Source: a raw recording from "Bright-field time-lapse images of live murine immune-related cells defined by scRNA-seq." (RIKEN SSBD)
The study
The depositors filmed single live mouse cells, then isolated each with an automated cell picker and assigned its type by single-cell RNA sequencing. One set covers three cell lines (T cell, leukemia, hematopoietic progenitor); the other, which includes this movie, covers primary peripheral blood mononuclear cells (CD4+ T, CD8+ T and B cells).

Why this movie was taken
It is one of many recordings in a collection pairing label-free images with sequencing-defined cell types; it was not chosen for a particular event and may be uneventful. It shows one primary B cell; any other cell in view is of unknown type. No treatment, stimulus or control is recorded; medium, temperature and substrate are unknown. Greyscale bright field, Nikon Ti2-E inverted microscope, 20x objective, one focal plane. There is no reporter: brightness is optical contrast and depends on focus. 30 frames, 1 min apart, 0 to 29 min, none dropped or averaged. The field is 32 x 32 µm, enlarged 4x to 0.08 µm per pixel, with fixed contrast. The crop appears to be re-centred on the cell (inferred), so travel across the dish cannot be read, and neighbours or debris may shift.

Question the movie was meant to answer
What do the shape, outline and internal texture of this B cell look like over 29 min, and do they change?

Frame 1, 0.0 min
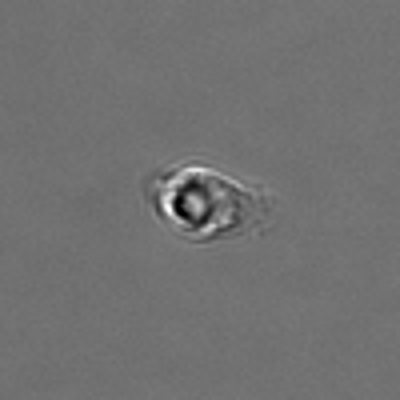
This is a single mouse blood B cell, normally a small, quiescent lymphocyte in which a large nucleus is wrapped by a thin layer of cytoplasm. Beneath its membrane lies an actin cortex. Myosin II tension there tends to round the cell, while local actin polymerization pushes out protrusions, so the outline reports the balance between the two. In other work, B cells polarize when they crawl or meet antigen or chemokine, with a thin lamellipodium at the front and a contracted uropod behind. With no stimulus recorded, the movie asks only how shape and texture behave in a cell whose identity was later read from its RNA.

The cell is already polarized rather than round. A compact, strongly refracting body, about 6-7 µm across, sits at one end, and the cell tapers at the other into a thin, faint, ragged-edged sheet that brings its length to roughly 9-10 µm. The sheet is probably a flat, actin-rich protrusion, though a trailing tail or retraction remnant would look similar in one frame. The high-contrast ring in the body is only about 3-4 µm across, narrower than a nucleus that nearly fills the cell, so it is probably a focusing effect of the thick, rounded end rather than the nucleus itself. The granular zone between body and sheet is probably organelle-rich cytoplasm. The continuous outline, without blebs, suggests an intact, living cell.

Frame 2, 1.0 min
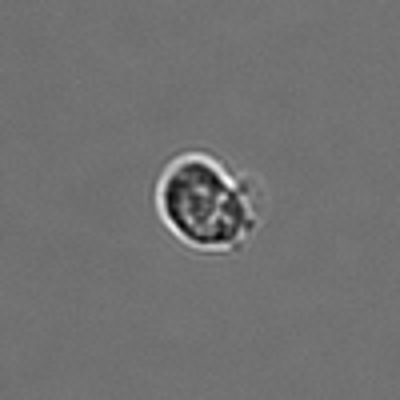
The B cell keeps its polarity: the thin sheet is still on the same side, while the body next to it looks blunter and more oval, roughly 7 by 6 µm inside its halo. The ragged taper has become a faint, rounded apron reaching about 2 µm beyond the body. That smooth, convex edge slightly favours an actin-driven lamellipodium over a passive tail or retraction remnant, with cortical tension probably holding the rest of the cell in its smooth curve. The small dense spots where the sheet meets the body may be membrane folds or ruffles.

Much of the change inside the cell is probably a focus shift, since a continuous halo now surrounds the body. The strong central ring seen at the start has given way to a mottled interior, so that ring should not be used to place the nucleus. The mottling could come from clumped chromatin, as in other resting lymphocytes, or from organelles; it does not show that the contents rearranged.

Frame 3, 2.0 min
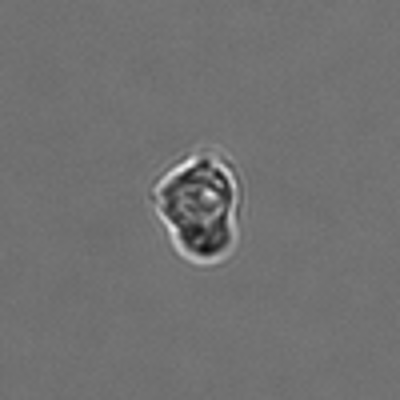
The B cell has reorganized its shape within a minute. The faint apron has disappeared from its former side, and the smooth oval has become a broad, angular part joined through a shallow waist to a rounded knob about 3.7 µm wide inside its halo; the whole cell is about 8 µm long. The long axis has also turned substantially, so the earlier polarity did not persist. Losing the apron this fast fits a labile actin protrusion, but a retracting tail could vanish just as quickly, or the cell may simply have rolled.

Actin pushing at the corners of the broad part, with myosin II squeezing the waist and knob, would probably produce this form. In crawling lymphocytes a similar knob is the uropod, which would make the broad end, with a very faint fringe at its tip, the front. Without readable travel, that assignment is a guess. The rounded, mottled region in the broad part may be the nucleus. The knob is more uniform than the body, so it could be mostly cytoplasm squeezed from it, and it gives no clear sign of the packed organelles of a uropod. The outline stays continuous, as expected of a living, active cell.

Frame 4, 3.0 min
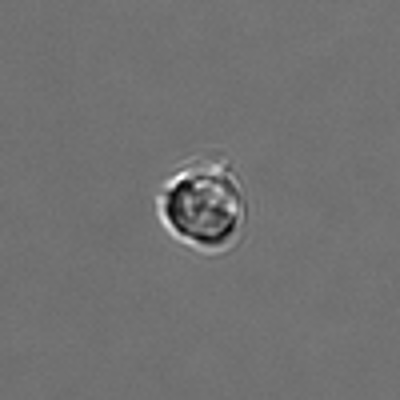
The B cell has pulled itself into a compact, nearly round body. The knob and waist are gone, and the main body now measures about 5.5-6 µm each way inside its halo, where the whole cell, measured the same way, was about 8 µm long. Myosin II tension in the cortex probably drew the knob's cytoplasm back into the body, as when a crawling lymphocyte retracts its uropod, though the cell tipping on end would also shorten its outline. If volume held, as expected over a minute, the smaller footprint implies a taller cell; the heavy, steep-looking rim on the former knob side fits that.

The broad side has not fully smoothed: a faint margin and a small tag remain opposite the lost knob, and a small corner persists at one flank. These are probably thin actin-supported folds or remaining attachments, so some asymmetry survives, though part of the margin may be diffraction. The interior stays mottled, but the nucleus cannot be outlined.

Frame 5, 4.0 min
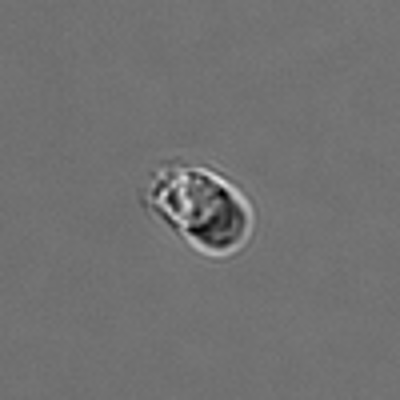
The B cell has repolarized, so its rounding lasted no more than about a minute. It is now a capsule about 8 µm long and 5 µm wide inside its halo, with a smooth dome at one end and a ragged, granular end near the flank that kept a small corner. Renewed actin protrusion, with myosin II tension narrowing the sides, could stretch a rounded lymphocyte this quickly. A cell that had been standing on end and then tipped over would also lengthen its outline.

The two ends clearly differ. The irregular end probably carries actin-rich ruffles, making it a possible front, but a uropod with folded membrane and clustered organelles would look much the same. The steep-looking dome, without ruffles, suggests tense cortex; like the earlier knob it is more uniform than the body and lies opposite the irregular margin. The rounded, mottled region between them may be the nucleus, with a shallow notch where it meets the dome, possibly a contractile constriction. Repeated loss and recovery of polarity points to active shape cycling, though this alone does not show crawling.

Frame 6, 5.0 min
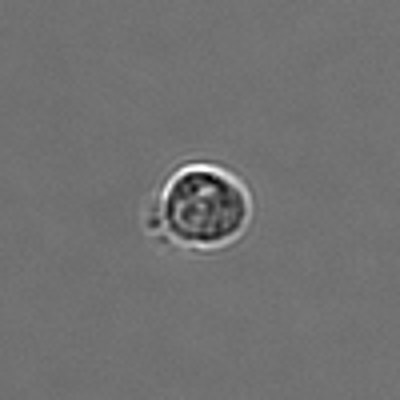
The B cell has rounded up again, its second collapse from an elongated shape in three minutes. The capsule, about 8 µm long, is now a body about 6 by 5.5 µm inside its halo, and the notch and ragged end have gone. Cortical myosin II tension probably outpaced actin protrusion and drew the ends together, making the cell taller if volume held. Tipping on end remains possible, although the return to roundness after each elongation fits a labile balance between protrusion and contraction.

Rounding is incomplete: a small tag with one or two dense spots projects roughly 1.5 µm from one flank, near the side that carried the ragged end. It is probably a remnant of those folds, perhaps held by a retraction fibre or attachment, though a small bleb or adherent debris could look similar. Inside, a curved boundary partly encloses a mottled region that may be the nucleus, but focus has changed too much to track its movement.

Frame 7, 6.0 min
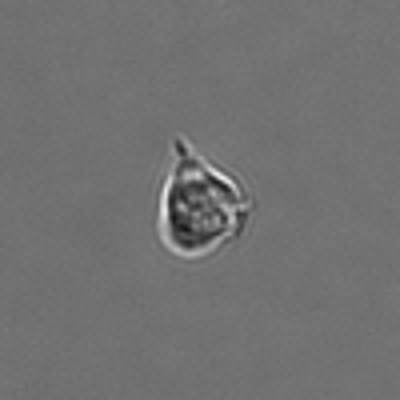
The B cell has broken its rounded shape again, this time into a teardrop nearly 9 µm long, with protrusions at two sites. One end tapers into a narrow spike about 1.5 µm long, while the flank roughly a third of the way around carries a thin, folded flap. The old tag is gone from its side, so either the cell resorbed it and built new protrusions elsewhere, or the whole cell turned.

The nearly straight sides converging on the spike suggest membrane and cortex under tension, probably a tail or retraction fibre held by an attachment at its tip. A bundle of polymerizing actin pushing outward could give the same shape. The flap is more likely an actin-rich ruffle or small lamellipodium. With two competing sites and no readable travel, front and rear cannot be assigned.

The smooth, blunt base probably remains contracted cortex. The mottled region fills the broad part, where the bulky nucleus would be expected, leaving the taper mostly to cytoplasm.

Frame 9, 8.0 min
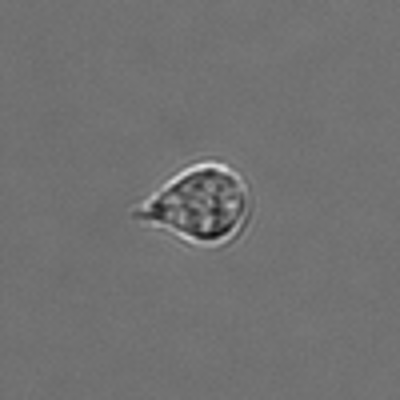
The B cell has gone through another full cycle: by 7 min it had drawn in both the spike and the folded flap to become a smooth disc about 6 µm across inside its halo, and by 8 min it had stretched into a teardrop again. This is its most complete rounding so far, with no tag left, so cortical myosin II tension probably overcame protrusion all around the cell. A cell standing on end, its tail hidden above or below it, would look similar.

The new teardrop is about 8 µm long, with a single spike of roughly 1.5 µm pointing some 70-80° away from the old one. Loss of the spike in between weakens the earlier idea of a lasting attachment at its tip. The cell probably built a new actin-supported protrusion or tail, though an unattached cell could have turned and tipped.

The smooth, domed opposite end lacks ruffles, so front and rear remain unassigned. Mottling fills the broad body, and the nucleus cannot be outlined.

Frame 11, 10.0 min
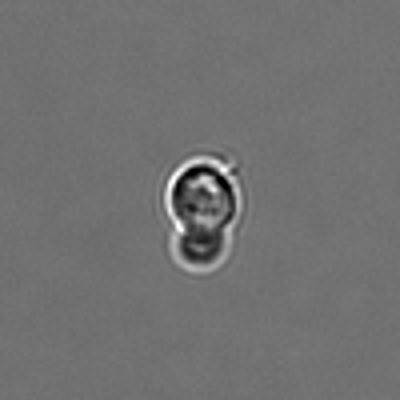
The B cell has replaced its spike with a waisted form: by 9 min it was a blunt oval about 8 by 6 µm with a ragged end, and by 10 min a rounded body about 5 µm wide joined through a neck to a smooth knob about 3.3 µm wide. Myosin II contraction at the neck probably squeezes cytoplasm into the knob, as in a lymphocyte uropod. A large bleb or a cell that has turned could look similar. A knob also appeared at 2 min and was drawn back within a minute, so this constriction need not mean division.

The knob's softer edge and broader halo suggest that it lies at a different height from the body. The compact ring at the same end at 9 min may be this knob seen partly over or under the body, which would fit a raised uropod, let the knob last longer than a minute and make tilting more plausible in the earlier roundings. A broader ring of the same kind lay at the blunt end at 0 min, so a rounded end may have been raised then too. The small tag at the opposite end is probably a remnant of the ragged folds, a possible but unproven front.

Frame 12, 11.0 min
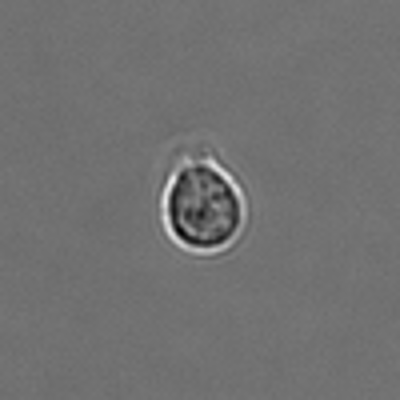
The B cell has taken its knob back into the body, leaving an egg-shaped cell about 5.5 by 6.5 µm inside its halo, where the waisted form was about 8 µm long. The neck widened rather than pinching through, which counts against division. Relaxed contraction at the neck, or cortical tension in the knob, would probably push its cytoplasm forward, though tipping could also hide a raised knob over or under the body.

Opposite the lost knob, the body now narrows to a blunt apex with two short stubs and a very faint, rounded apron reaching about 2 µm beyond. This resembles the apron at 1 min and is probably a thin lamellipodium, with the stubs as folds at its base, although diffraction may add to its edge. The ragged end at 9 min, the tag at 10 min and this apron all lie toward the same end, so the cell has probably kept one protrusive side while it made and absorbed the knob. That modestly favours a uropod-to-front axis, but without readable travel this remains a guess. The body is evenly mottled, and the nucleus still has no clear boundary.

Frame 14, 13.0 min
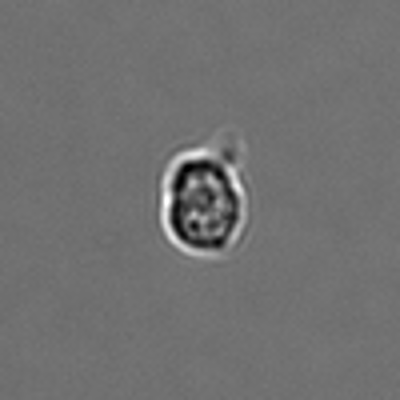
The B cell has kept its protrusive side for about four minutes while the rest of its shape changed, its longest-lasting polarity so far: the ragged end of 9 min, the tag of 10 min, the apron of 11 min and the protrusions of 12 and 13 min all lie within about 75° of one another. By 12 min the body had nearly rounded, to about 6 µm inside its halo, and the broad apron had narrowed to a dense tag about 1.5 µm long. By 13 min a faint lobe reached about 2 µm beyond the body, with a dense spot at its base and its position some 35° around the edge.

Actin probably disassembled across much of the apron and then drove a narrower sheet outward, with the spot a fold at its base. A ruffle sliding sideways, the cell turning, or a small tail would look similar.

The body has lengthened to about 7 by 5.5 µm, with corners and shallow dents on both flanks, perhaps a weak cortical constriction. The central dark patch may be clumped chromatin, but the heavier rim suggests a focus change, so nuclear rearrangement cannot be inferred.

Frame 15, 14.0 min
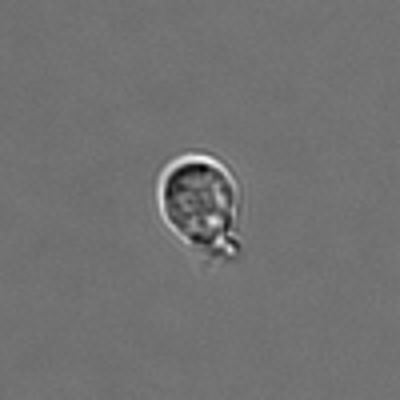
The B cell has moved its protrusive activity about 120° around its edge, ending the polarity that had lasted since about 9 min. The faint lobe and its basal spot are gone, and that side is now part of a smooth dome, as if cortical tension had drawn the old sheet in. A dense, folded tag about 1.5-2 µm long has appeared where the body had a corner at 13 min, with a very faint fringe beside it. The corner may therefore have been an early or weakened cortical site where actin broke through.

The tag is probably a cluster of ruffles and the fringe a thin lamellipodium, but a small uropod with retraction remnants, or a turned cell, would look similar. The flank dents have smoothed into an egg-shaped body about 5.5 by 6.5 µm, so any constriction there was transient. The bright granule near the tag's base may be an organelle or folded membrane; the nucleus still cannot be outlined.

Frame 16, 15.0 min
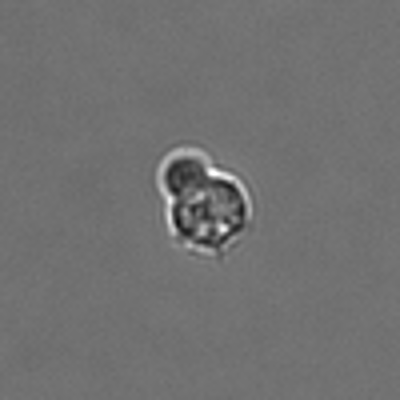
The B cell has pushed a smooth, round knob, about 3-3.5 µm wide, out of its tense-looking dome, while the tag on the opposite side has shrunk to a small point. The bright granule still lies near the tag's former base, so a large turn of the cell is less likely than a real change in shape. Myosin II tension probably squeezed cytoplasm through a weakened or constricted stretch of cortex as actin in the ruffles disassembled.

This is the third clear knob, after those at 2 and 10 min. Its position opposite the ruffled side again fits a uropod, but its near-spherical form and even texture, compared with the granular 6 µm body, suit a bleb at least as well. Its softer, broader halo suggests a different height from the body, so defocus may hide organelles inside. The bulky nucleus probably remains in the body, and the earlier knobs' recovery makes division an unlikely explanation.

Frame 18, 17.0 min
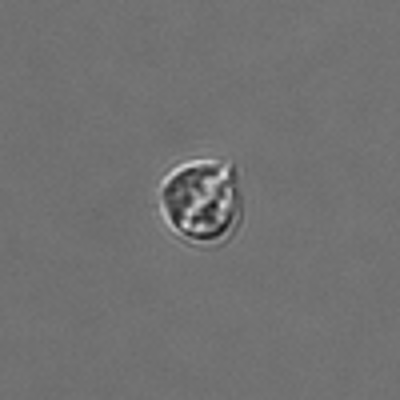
The B cell has taken in another knob by widening its neck, then nearly rounded again. At 16 min the knob and body formed one capsule, roughly 8 µm long and 4.5-5 µm wide, with a smooth dome where the knob had been. Cytoplasm probably flowed through a relaxing constriction into the dome, again arguing against division. This exchange also makes my repeated uropod reading less secure: T cells with a weakened branched-actin network push balloon-like blebs from their leading edge (PMC7028084), so a knob could equally be a bleb-like front.

Meanwhile, the opposite end flared between two points joined by a faint, straight edge, probably a thin actin-supported sheet or membrane held taut between attachments. By 17 min that end had become a tense-looking dome, leaving a body about 5.5-6 µm across with one short spike some 60° from the former flank point. Cortical contraction with renewed local protrusion could explain this, as could turning. The mottled interior and bright oblique streak do not identify the nucleus.

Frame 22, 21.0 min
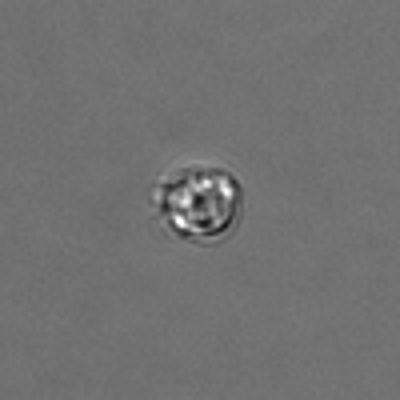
The B cell has gone through another cycle of spreading and rounding, with its protrusive site changing almost every minute. At 18 min, one side flared into a fan whose straight, thickened edge ran about 6 µm between two ragged points, opposite a smooth dome. This repeats the two-point form of 16 min. It is probably an actin-rich sheet seen partly edge-on, or membrane pulled taut between ruffles.

By 19 min the cell had drawn the fan into a smooth egg with one short spike, probably by cortical contraction. At 20 min a granular, uneven knob about 2.5 µm wide projected some 140° away. Its rough texture suits a folded protrusion or uropod better than the smooth, possible bleb of 15 min. By 21 min only a short tag remained, another 80-90° around a body nearly 6 µm across.

New protrusions could arise this quickly, but a loosely attached cell rolling with one persistent protrusion would look much the same at one-minute sampling.

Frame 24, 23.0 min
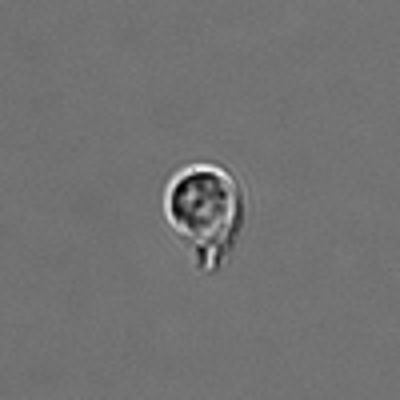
The B cell has nearly rounded once more, then put out a stalk at a new site. The short tag stayed on the same side from 21 to 22 min but shrank to a small refracting point on a smooth oval about 5.5 µm across inside its halo. Cortical tension probably absorbed its folded membrane as its actin disassembled. Its fixed position over that minute shows that the site of asymmetry does not always jump between frames.

By 23 min that side is a smooth curve, and a stalk about 2 µm long extends some 90° away, making the cell roughly 8.5 µm long. Its nearly parallel sides suggest a narrow cylinder or folded sheet, unlike the earlier tapering spikes. A dark ridge along the adjoining flank runs toward it, probably a membrane fold or thin veil drawn into its base. The stalk could be an actin-rich protrusion or a uropod-like tail; a cell rolling as its tag lengthened would also fit. The mottled region stays in the body, where the nucleus probably remains.

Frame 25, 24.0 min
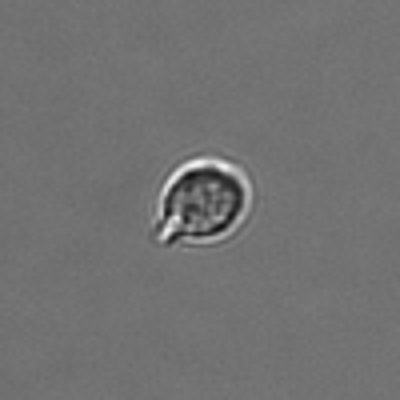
The B cell appears to have kept its stalk for a full minute while shortening it and shifting its position some 55° around the edge. The same narrow, refracting core with denser sides now projects only about 1-1.5 µm from a smooth, egg-shaped body, roughly 6.3 by 5.5 µm inside its halo. That shared structure makes one persistent protrusion more likely than loss and replacement. It does not settle how the stalk moved: the mottled interior cannot be matched between the two frames at any angle, so it neither confirms nor excludes a turn of the whole cell. A folded stalk sliding along the cortex, or a rapidly rebuilt one, remains possible at one-minute sampling.

The dark ridge beside the old stalk has gone, so its membrane fold or veil was probably drawn smooth as cortical tension rounded that flank. The stalk's core seems to run a short way over or under the body, so tilting could account for part of the shortening and partial retraction for the rest. The body is evenly mottled, still without a traceable nucleus.

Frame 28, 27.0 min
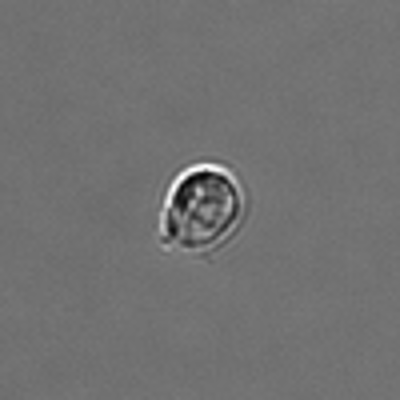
The B cell has kept its protrusive side for three minutes while reshaping what grows there, a steadier polarity than at 18-23 min. By 25 min the stalk had given way to a broad, ragged margin on the same side of a capsule about 7 µm long, opposite a smooth dome. The stalk probably opened into actin-rich ruffles, or tilted to show a folded sheet face-on.

By 26 min the cell had nearly rounded to 6 µm, leaving a small point and a very faint fringe. Cortical tension probably absorbed most of the sheet. By 27 min a dense strip about 3 µm long lay against the flank, ending in a small tip near that point and partly separated from the body by a lighter cleft. It is probably a new ruffle or a folded-back tail.

This favours local remodelling over free rolling here, although small tilts remain possible. The curved line inside the body may border the nucleus, but focus could also produce it.

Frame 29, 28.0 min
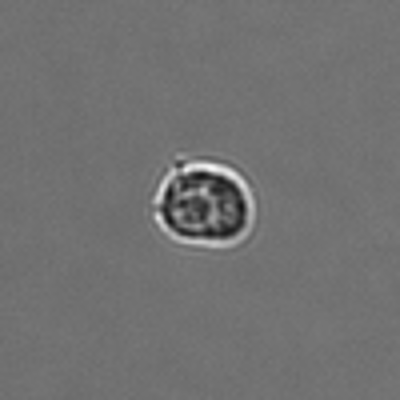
The B cell has drawn its dense flank strip back in and rounded again, now a smooth, broad oval about 6.5 by 5.5 µm inside its halo. Cortical myosin II tension probably flattened the fold against the body as its actin disassembled, closing the cleft that had set it apart.

Two small refracting points remain, about 3.5 µm apart and joined by a nearly straight stretch of edge. One lies some 35-40° from the old tip. The other is a short tag about 100° away, where the edge was smooth a minute ago. They could be the ends of one sheet pulled taut, as in the two-point forms of 16 and 18 min, or separate ruffle remnants. A turn of the cell would also move the tip, so my preference for local remodelling over rolling is now weaker.

The dark central patch may be clumped chromatin, but the more even halo points to a focus shift, so it does not show nuclear rearrangement.

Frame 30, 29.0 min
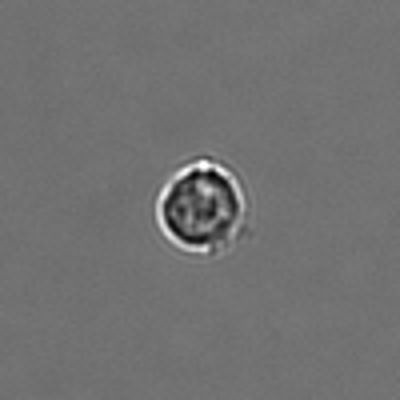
The B cell ends the movie with its protrusive side nearly opposite where it was a minute ago. The two points have left their flank, which is now smooth, and about 160° away the edge breaks into faint, ragged folds between two spots roughly 2.5-3 µm apart. These are probably actin-rich ruffles emerging through a weakened stretch of cortex. Because they resemble the earlier two-point margin, though, the whole cell could instead have turned. The mottled interior looks most alike after a turn of only about 20°, but too weakly to exclude a larger one. The body has rounded to about 6 µm, except for a blunt apex with a bright spot some 25-30° from the lost tag. That spot may be the tag's remnant folded against the body, which would favour new protrusion over turning, but focus could brighten it too.

Over 29 min this cell has stayed intact and undivided, alternating between rounding and short-lived asymmetry. That fits a labile balance of cortical tension and actin protrusion, possibly with some rolling. Crawling, a lasting front and nuclear movement remain undemonstrated.

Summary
A resting B cell is mostly nucleus inside a thin layer of cytoplasm. Its outline depends on cortical myosin II tension, which rounds it, and actin polymerization, which pushes out sheets and folds. This cell repeatedly shifted between the two states. It began polarized, 9-10 µm long with a thin, ragged sheet (0 min), rounded to about 6 µm at 3, 5 and 7 min, and between these stretched to about 8 µm as a capsule (4 min) and 8-9 µm as a teardrop (6 and 8 min). Knobs about 3-4 µm wide appeared at 2, 10 and 15 min, and each was back in the body or broadly merged with it a minute later, so they were not divisions. One side stayed protrusive from about 9 to 13 min and another from 24 to 27 min; at other times the protrusive site often moved within a minute. The cell ended nearly round with small ragged folds, intact and undivided. Actin and myosin are inferred, and rolling may have caused some of the apparent changes.

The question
The movie answers this partly. Shape and outline clearly change: the tapered cell at 0 min, compact body with a tag at 5 min, dented oval with a faint lobe at 13 min, near-round cell at 21 min and blunt-apexed cell at 29 min show a labile outline around a body usually 5.5-7 µm across. This is not simply how every B cell looks under this imaging: of three other B cells from the same collection, one stayed nearly circular for all 30 frames and two changed shape about as much as this one. What drives each change is less clear, because a cell turning or tipping between one-minute frames could mimic new protrusions, and the interior cannot be matched well enough between frames to measure turning. The interior looks mottled for most of the movie, but its pattern changes along with the halo and rim, as at 0, 13 and 21 min. Focus could explain this, so nuclear or organelle rearrangement is not shown.

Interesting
1. The B cell made and resorbed three knobs (2, 10 and 15 min), each seen standing out in a single frame, although a ring at the same end at 9 min may be the second knob already raised. The knobs are more uniform inside than the body and lie roughly opposite the ragged or tagged side, as do the domes at 4, 16 and 25 min. They could be uropods, blebs or a bleb-like front squeezed out by contraction; blebs grow within tens of seconds (PMC9337749), which would fit. I am confident that they were reabsorbed, but unsure of their type. Imaging labelled actin and myosin every few seconds, with and without a myosin II inhibitor, would separate these.

2. Elongation and rounding alternated throughout without recorded stimulation. This could reflect spontaneous cortical instability, a response to handling or substrate, or tipping of a loosely attached cell. I am moderately confident that real deformation contributes. The quiet and active B cells elsewhere in the collection suggest that activity varies between cells or preparations. Fast 3D membrane imaging of many cells on adhesive and non-adhesive surfaces would test it.

3. The protrusive side lasted about four minutes from 9 min, outliving the second knob, and about three minutes from 24 min, following a stalk that apparently persisted from 23 min. This could mark brief polarity memory, perhaps from local membrane folds or cortex. My confidence is low, since sites moved quickly elsewhere. Tracking protrusions against a surface bead or centrosome marker would separate memory from turning.

